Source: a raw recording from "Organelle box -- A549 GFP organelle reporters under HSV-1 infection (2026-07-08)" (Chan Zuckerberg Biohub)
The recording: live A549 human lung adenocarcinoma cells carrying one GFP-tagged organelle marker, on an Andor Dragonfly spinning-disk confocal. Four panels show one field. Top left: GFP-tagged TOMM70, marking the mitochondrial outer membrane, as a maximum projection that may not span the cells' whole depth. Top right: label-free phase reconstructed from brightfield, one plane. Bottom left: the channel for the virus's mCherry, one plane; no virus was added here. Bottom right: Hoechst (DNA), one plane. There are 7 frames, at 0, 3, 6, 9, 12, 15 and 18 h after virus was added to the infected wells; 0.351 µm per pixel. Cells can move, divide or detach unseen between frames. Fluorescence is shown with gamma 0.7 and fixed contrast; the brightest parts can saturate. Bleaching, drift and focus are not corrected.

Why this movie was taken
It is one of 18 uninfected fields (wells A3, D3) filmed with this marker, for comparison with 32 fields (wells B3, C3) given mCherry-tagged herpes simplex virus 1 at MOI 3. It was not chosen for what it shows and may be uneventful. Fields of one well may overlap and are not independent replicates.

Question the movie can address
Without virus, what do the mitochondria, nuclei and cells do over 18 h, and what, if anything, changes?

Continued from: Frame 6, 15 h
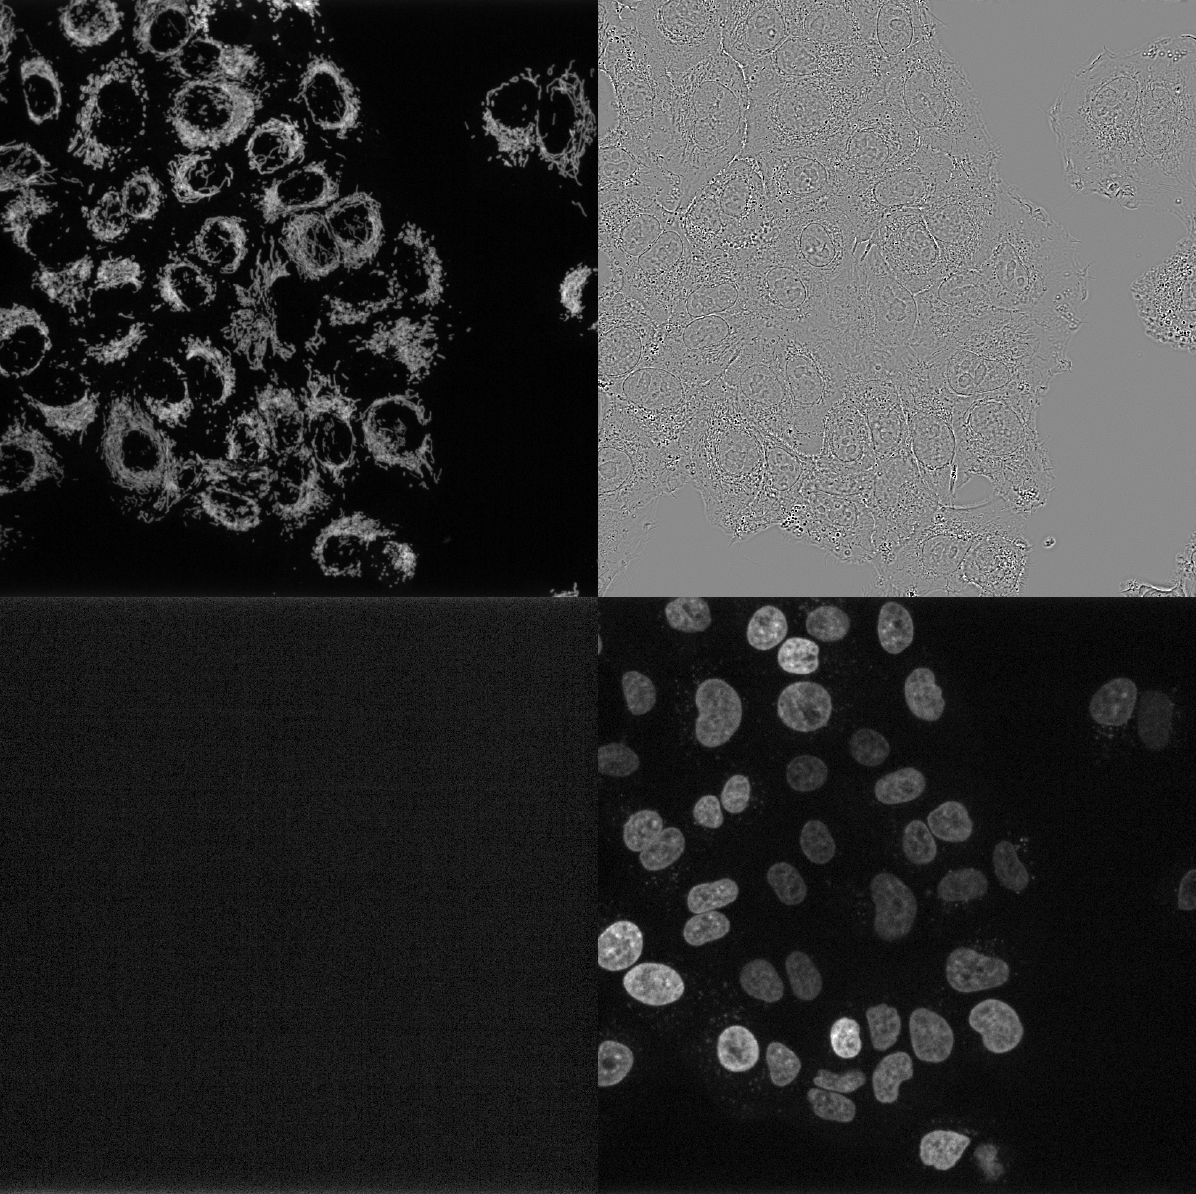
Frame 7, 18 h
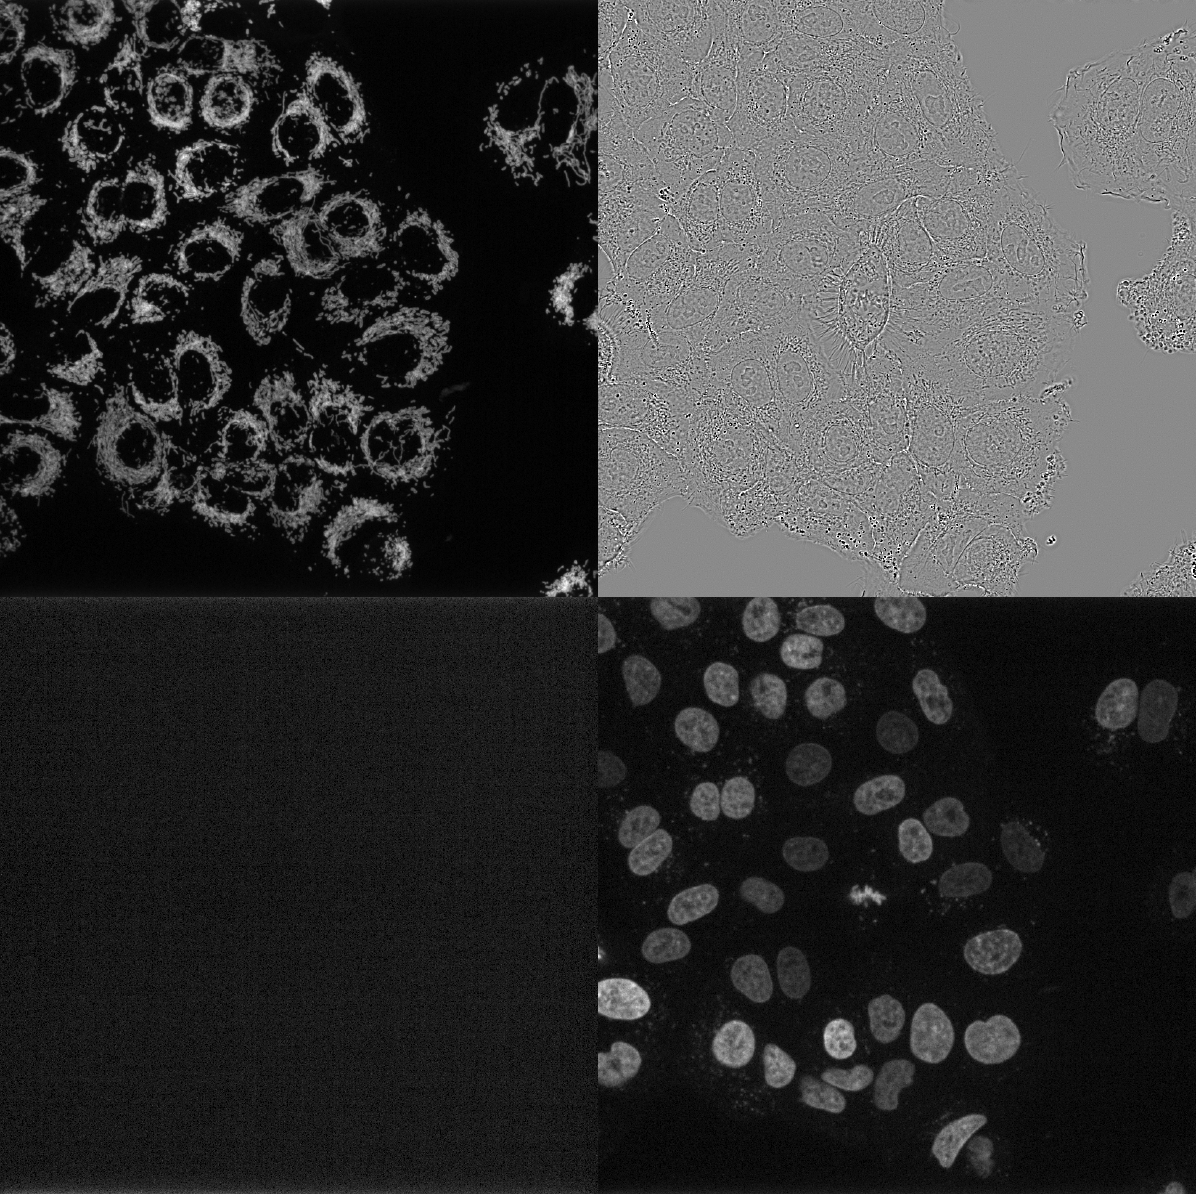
Division continues at 18 h, now more slowly: two cells have very probably divided since 15 h, and a third is in prometaphase or early metaphase. Both that divided lie in the upper island, where the large kidney-shaped and round nuclei have been replaced by pairs of smaller ones, each with mitochondria around it. The central cell with the long mitochondria has entered mitosis: its chromosomes form a ragged plate, and its body has drawn in to a narrow lens with radiating retraction fibres. Its parallel mitochondria have drawn into a compact layer around the spindle region, so extensive filaments can be reorganised within three hours. A cell cut off at the left edge has also rounded up, with a bright, irregular fragment of chromatin in place of its interphase nucleus, so it is probably in mitosis too.

At the lower margin, the irregular, daughter-sized nucleus has bent into a crescent around the suspected stressed cell, with its mitochondria curving the same way. Phase still shows a boundary between the two cells, so compression as the new cell spreads against its neighbour is the simpler reading, though early engulfment remains possible. Without virus, the threadlike mitochondrial networks persist through 18 h, with the largest changes accompanying division and cell shape.

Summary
A549 cells keep crawling and cycling while they have free surface, and their mitochondria follow each change in cell shape. From 0 to 3 h the cells mainly spread and rearranged, and several mitochondrial crescents became fuller rings around nuclei. One cell very probably divided by 6 h and another by 9 h, when two more were in metaphase. About seven cells divided between 9 and 12 h, five by 15 h and two by 18 h, with one more in mitosis at the end and a second, cut off at the edge, probably so. Visible nuclei, including cut ones, rose from about 33 to 49, close to these 16 inferred divisions, although movement across the field edges also affects the count. Cell cover rose from about 64 to 80% of the field.

Dividing cells drew in on retraction fibres and gathered their mitochondria into a compact shell. Their daughters respread with rings, crescents or threadlike networks within three hours. Cdk1-driven Drp1 fission is known from other work (PMC3542011); these frames show the change in layout, not the molecules. One suspected stressed cell persisted throughout.

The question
The movie answers the question partly. Without virus, mitochondria stayed largely threadlike from 0 to 18 h, with no lasting, population-wide fragmentation or collapse: traced pieces averaged about 12 µm at 0 h, 10 µm at 12 h and 11 µm at 18 h. Their clearest changes accompanied division (edge cell, 6 to 9 h; central cell, 15 to 18 h) and cell reshaping. TOMM70 signal per mitochondrial area fell by about a quarter here and in three other control fields, while the area covered by mitochondria grew, so spreading or bleaching explains this without loss of the organelle. Hoechst per nucleus about halved, as dye was shared among daughters and probably bleached. Interphase nuclei mostly kept smooth outlines and textured chromatin, while the island became more crowded through division, mostly between 9 and 15 h. The mCherry channel stayed at background; in one infected field it clearly filled cells by 12 h. Rounding, shell-like mitochondria and shape changes therefore need not indicate infection. Three-hour gaps hide fission, fusion and most mitoses, TOMM70 does not report mitochondrial function, and one field cannot represent all controls or show what HSV-1 changes.

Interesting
1. The cell with the three-lobed nucleus drew its lobes into two by 9 h, rounded by 12 h and very probably left two smooth nuclei by 15 h. Smoothing began before division, so rebuilding the nucleus after mitosis may have completed rather than caused it, and chromosomes could be missegregated. I am fairly sure of the division and unsure of its accuracy. Labelled histone and lamin, imaged every few minutes and followed by chromosome counts, would test this.

2. At the lower margin, a cell that probably entered mitosis by 12 h had one nucleus at 15 h with about 60% of its earlier area and half its Hoechst signal, so it probably divided with its sister out of view. By 18 h that nucleus curved around the compact neighbour. Compression is likeliest; early engulfment is possible, because crescent nuclei mark the outer cell in entosis (PMC10907354), but the two cells still show a boundary. I am moderately sure of the division, not of engulfment. Membrane-labelled z-stacks of a larger field and ROCK inhibition, which suppresses entosis in other cells (PMC5505699), would help.

3. Divisions clustered between 9 and 15 h. Net nuclear counts rose strongly in that window in both A3 fields compared (39 to 48 and 54 to 76), but in another field of this same well they rose only from 61 to 66, and to 73 by 18 h. That weakens a cause shared by the whole well, such as a medium change; local synchrony, chance or a variable Hoechst/light-induced delay remain. I am fairly sure of the cluster here, not of its cause. A cell-cycle reporter across all control wells, with and without Hoechst and at different light doses, would test it.

